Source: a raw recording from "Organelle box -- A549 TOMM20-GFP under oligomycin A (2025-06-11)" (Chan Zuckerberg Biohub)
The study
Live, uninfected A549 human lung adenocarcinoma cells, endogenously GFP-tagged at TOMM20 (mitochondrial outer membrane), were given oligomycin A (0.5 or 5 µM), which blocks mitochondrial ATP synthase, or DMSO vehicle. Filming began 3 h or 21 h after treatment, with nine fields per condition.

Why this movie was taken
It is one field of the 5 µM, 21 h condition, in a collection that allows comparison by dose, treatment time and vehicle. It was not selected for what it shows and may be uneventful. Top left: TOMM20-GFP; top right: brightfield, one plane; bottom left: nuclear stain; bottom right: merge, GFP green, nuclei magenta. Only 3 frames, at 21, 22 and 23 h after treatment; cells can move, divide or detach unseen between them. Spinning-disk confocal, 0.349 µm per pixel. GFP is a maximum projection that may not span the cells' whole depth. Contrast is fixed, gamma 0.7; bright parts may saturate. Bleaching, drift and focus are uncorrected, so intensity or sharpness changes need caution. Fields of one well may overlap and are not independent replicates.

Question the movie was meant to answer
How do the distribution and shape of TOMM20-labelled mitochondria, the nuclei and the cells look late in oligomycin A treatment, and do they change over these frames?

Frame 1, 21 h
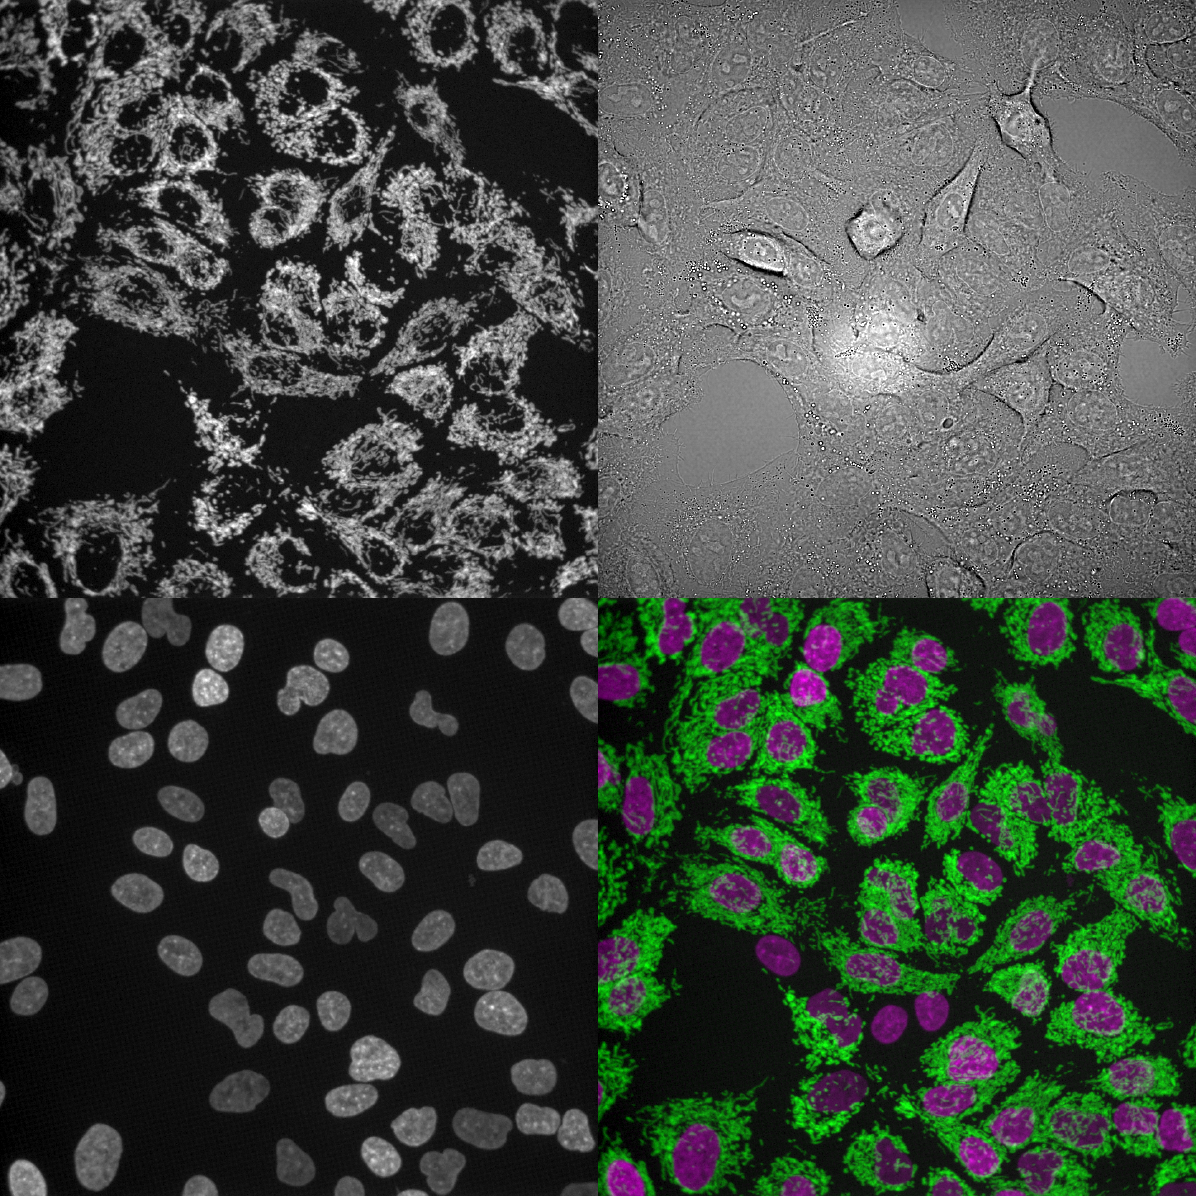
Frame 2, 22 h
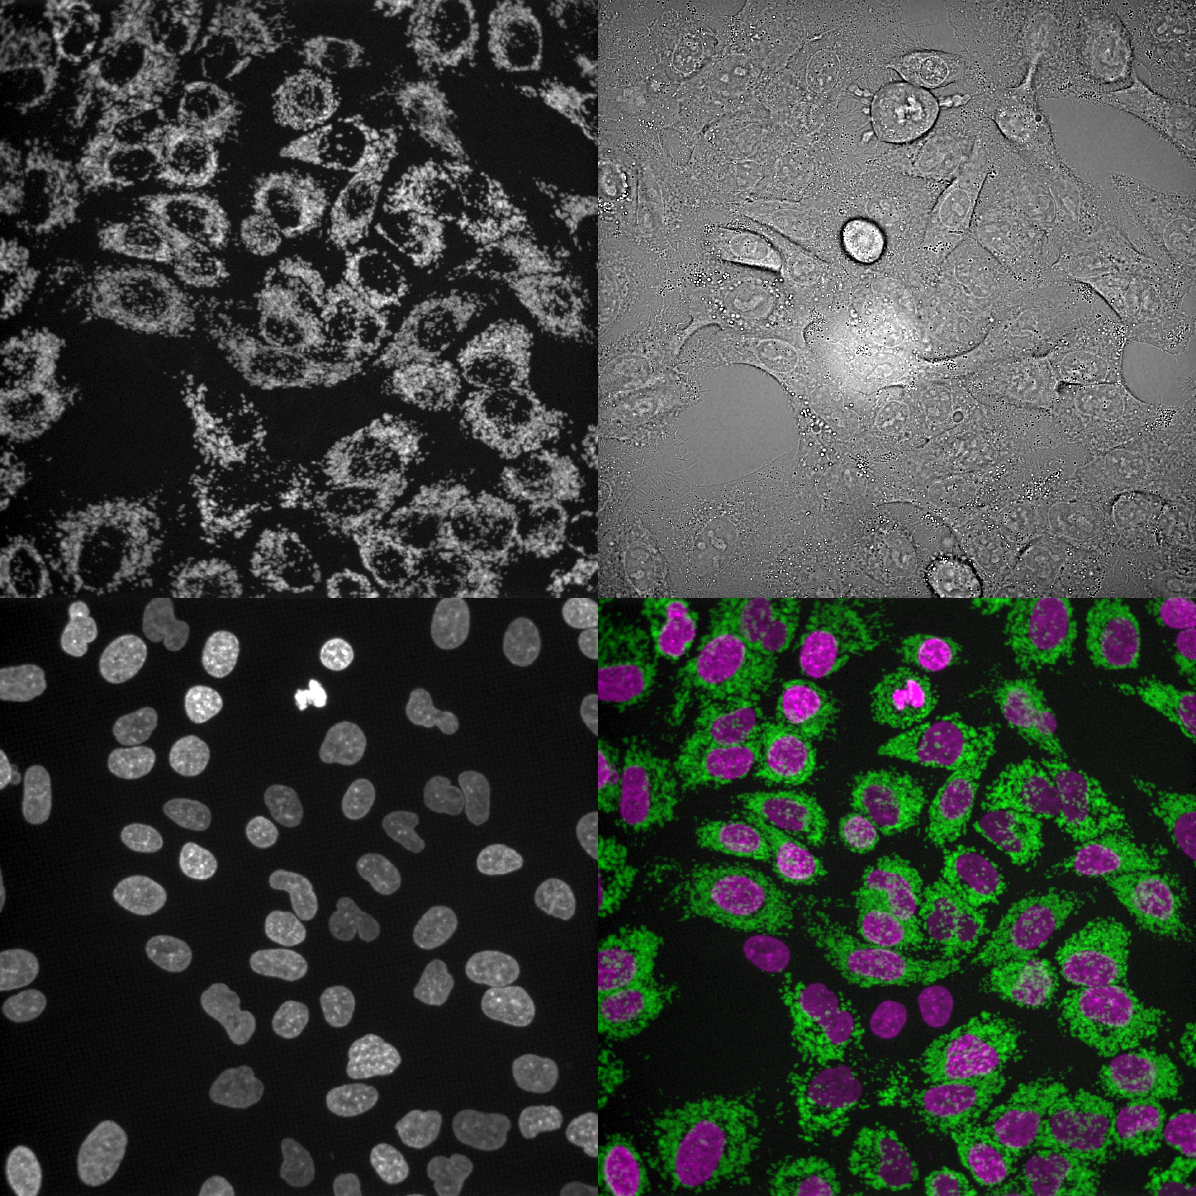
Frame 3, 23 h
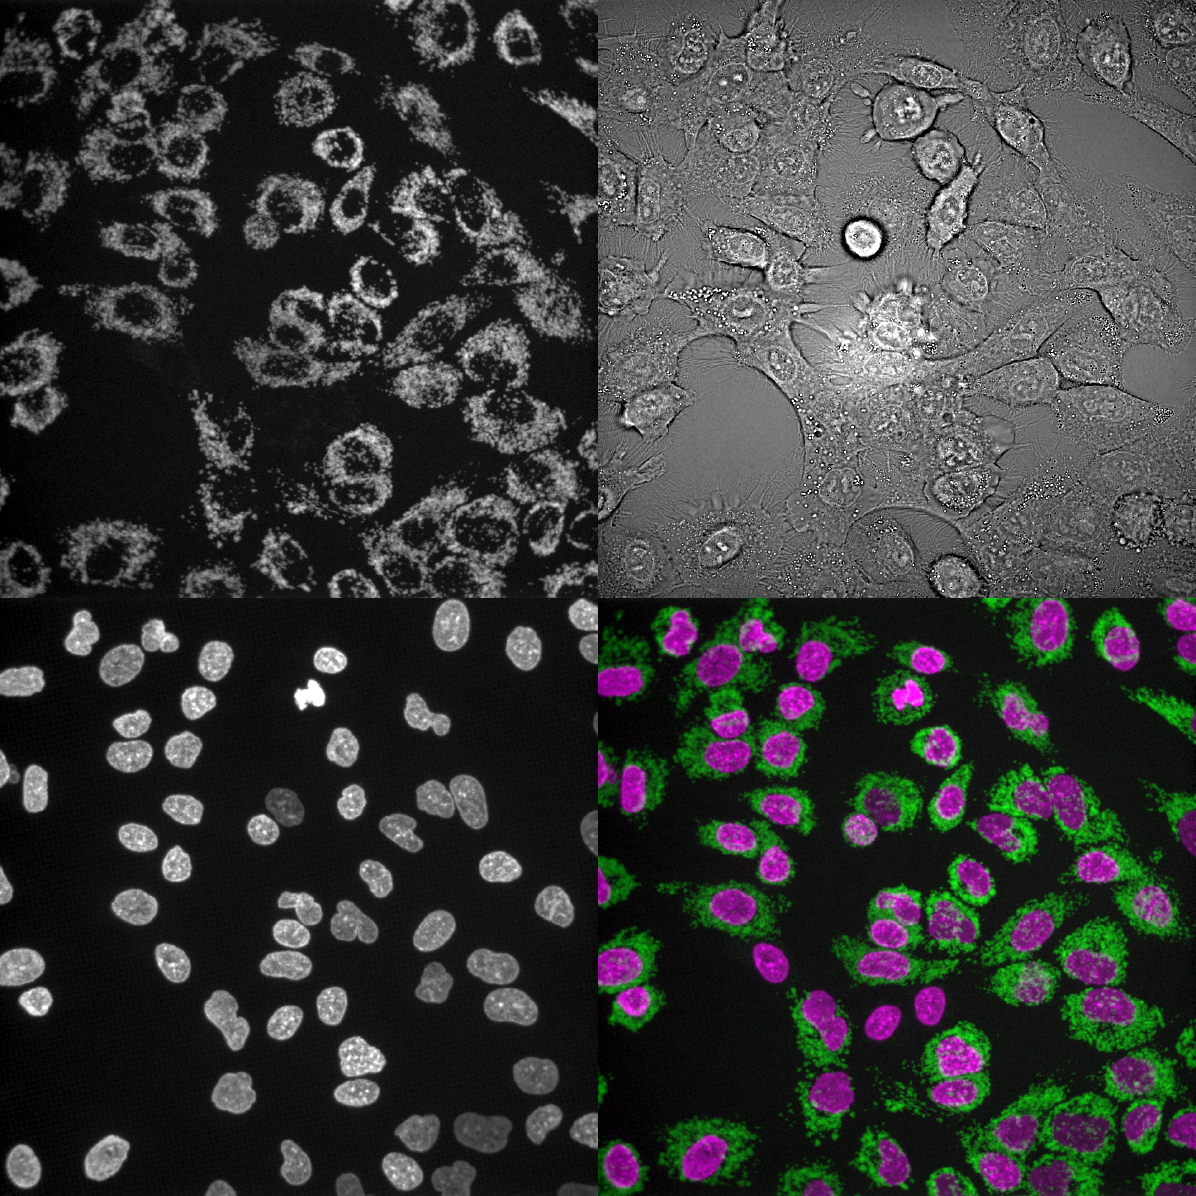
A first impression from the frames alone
Mitochondria fragment across the field an hour before most cells retract. The frames show rods and threads at 21 h becoming short rods and dots by 22 h, while most cells still look flat in brightfield. Retraction fibres, tight perinuclear TOMM20 rings and wrinkled nuclei are widespread only at 23 h. Cells that had tolerated about 21 h of oligomycin changed together once filming began, and my earlier notes say vehicle fields change less. Inference: chronic ATP synthase block leaves little reserve. The synthase can no longer run backward to support membrane potential, so a small light or handling stress could trigger OMA1/OPA1 or DRP1 fragmentation and then adhesion failure. The order of events is fairly secure; the cause is not.

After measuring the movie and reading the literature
Drugged cells' mitochondria shorten before most cells shrink
In lung cancer cells kept about 21 hours in oligomycin, the mitochondria of most measured cells became more dot-like within an hour of filming and many cells shrank an hour later; one of two drug-free fields showed a later, milder change, and whether filming or the drug sets it off is untested.

Two things are not shown. No unfilmed or light-dosed wells exist here, so the trigger cannot be tested; and the proposed order was not found cell by cell. Only 12 of 28 tracked main-movie cells lost mitochondrial coherence at 22 h with an intact nucleus and then shrank at 23 h, and the two changes are uncorrelated (rho 0.04).

The field-level observation stands. Long TOMM20 threads at 21 h are short rods and dots at 22 h, while most cells look flat; retraction fibres spread at 23 h. Coherence fell in 22 of 28 cells at 22 h, against 6 of 28 when frame 1 was blurred and dimmed. Nuclei lost over 15% of area in 0 of 28 at 22 h and 16 of 28 at 23 h. The GFP-positive area had begun to fall by 22 h. Line persistence also fell, but its control fell too, and both measures rebound at 23 h, when the image is blurrier; a maximum projection that missed depth could contribute.

The other movies limit the story. Coherence fell at 22 h in 14 of 19 cells of the second 5 uM field (weak per cell, p 0.145) and 11 of 12 at 0.5 uM. It did not in vehicle: 4 of 14 and 9 of 16. One vehicle field had changed by 23 h (14 of 16); the other kept threads. Against this contrast, object length falls in vehicle too, and persistence does not separate drug from vehicle. Vehicle nuclei shrink mildly, to 0.91 and 0.92, against 0.83 in drug.

Two facts favour a session stress acting on drug-weakened cells, which I put at about 45%. After 21 h, drug and vehicle cells start with the same coherence (0.301 and 0.298) and then part at 22 h. And the 5 uM 3 h field, already dotted at its first frame, collapses after the same filming time but only 5 h of drug, with all 17 tracked nuclei shrunken. That is one field without its 3 h vehicle partner. Progressive drug action (about 30%) or a well difference (about 15%) could explain much. One well per condition means the p values cannot prove a drug effect.

OMA1/OPA1 or DRP1 involvement is untested; 24 h oligomycin raised TMRE in another line. The nearest opened paper already links imaging light, mitochondrial fission as a stress sign and cell retraction. No source paper reports this movie. What remains is a caution about reading later frames as drug phenotype alone, and a testable sensitisation idea.

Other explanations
1. Oligomycin effect progressing by itself, not set off by filming: about 30%. For: 22 h coherence loss and 23 h shrinkage are stronger in drug; 3 h drug cells are already more dotted at their first frame (0.283 against 0.301, p 0.007). Against: needs similar timing at 5 h and 23 h of drug. Untested without unfilmed wells.
2. Well or chamber difference unrelated to drug: about 15%. One well per condition; cannot be excluded.
3. Focus, bleaching or projection making threads look broken: about 10% for 22 h. GFP is a maximum projection that may not span the cell, so a depth change could clip threads. Uniform blur and dimming did not reproduce the coherence or object-length fall, but could produce the R11 fall in the main movie; a depth change itself was not testable without z-stacks. It is a larger concern at 23 h.
4. Crowding by contraction: unlikely at 22 h (0/28 nuclei >15% smaller), possible at 23 h.
5. OMA1/OPA1 or DRP1 through lost reverse ATP-synthase action: a mechanism compatible with the best guess or rival 1, untested. 24 h of 3 uM oligomycin raised TMRE in SH-SY5Y cells, so depolarisation at rest should not be assumed.

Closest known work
Nearest opened: PMC4971503 (passages). Same: it treats mitochondrial fission as an early stress indicator and light-induced cell retraction as a phototoxicity sign. Different: CHO-K1, minutes-scale imaging, no oligomycin, and its own mitochondria showed limited fission. Left as new here: only the description in oligomycin-treated TOMM20-GFP A549 cells of a 22 h shape change before field-wide shrinkage.
PMC11853634 (passages): laser exposure reshapes mitochondria; fibroblasts, red dyes, pearl-necklace form.
PMC7914502 (passages): oligomycin, OPA1/OMA1 and mitochondrial shape in SH-SY5Y; TMRE raised at 24 h; no filming sequence.
PMC5346411 (passages): membrane-potential threshold for OMA1/DRP1 fragmentation; no retraction sequence in passages read.
PMC6277708 (opening only, a check, not opened): blue light and mitochondrial fission in retinal cells.
PMC12738901 (opening only, a check, not opened): light dose changes mitotic timing, size and activity.

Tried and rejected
My own earlier draft said vehicle fragments about equally; tracked cells did not support this at 22 h (4/14 and 9/16) and it is withdrawn. It rested on field-level object length and R11, where vehicle also falls. Connected-skeleton length was unusable because touching mitochondria merged and blur alone moved it. The first persistence ratio had near-zero denominators. Brightfield texture missed retraction. Nuclear-stain brightening was not used: in one vehicle field it is absent (1.03). Tracking kept only 28, 19, 12, 14, 16 and 17 cells; cells that moved far, lay at the edge or had few resolvable mitochondria were lost, which may favour quieter cells. No correction was made for the many comparisons.

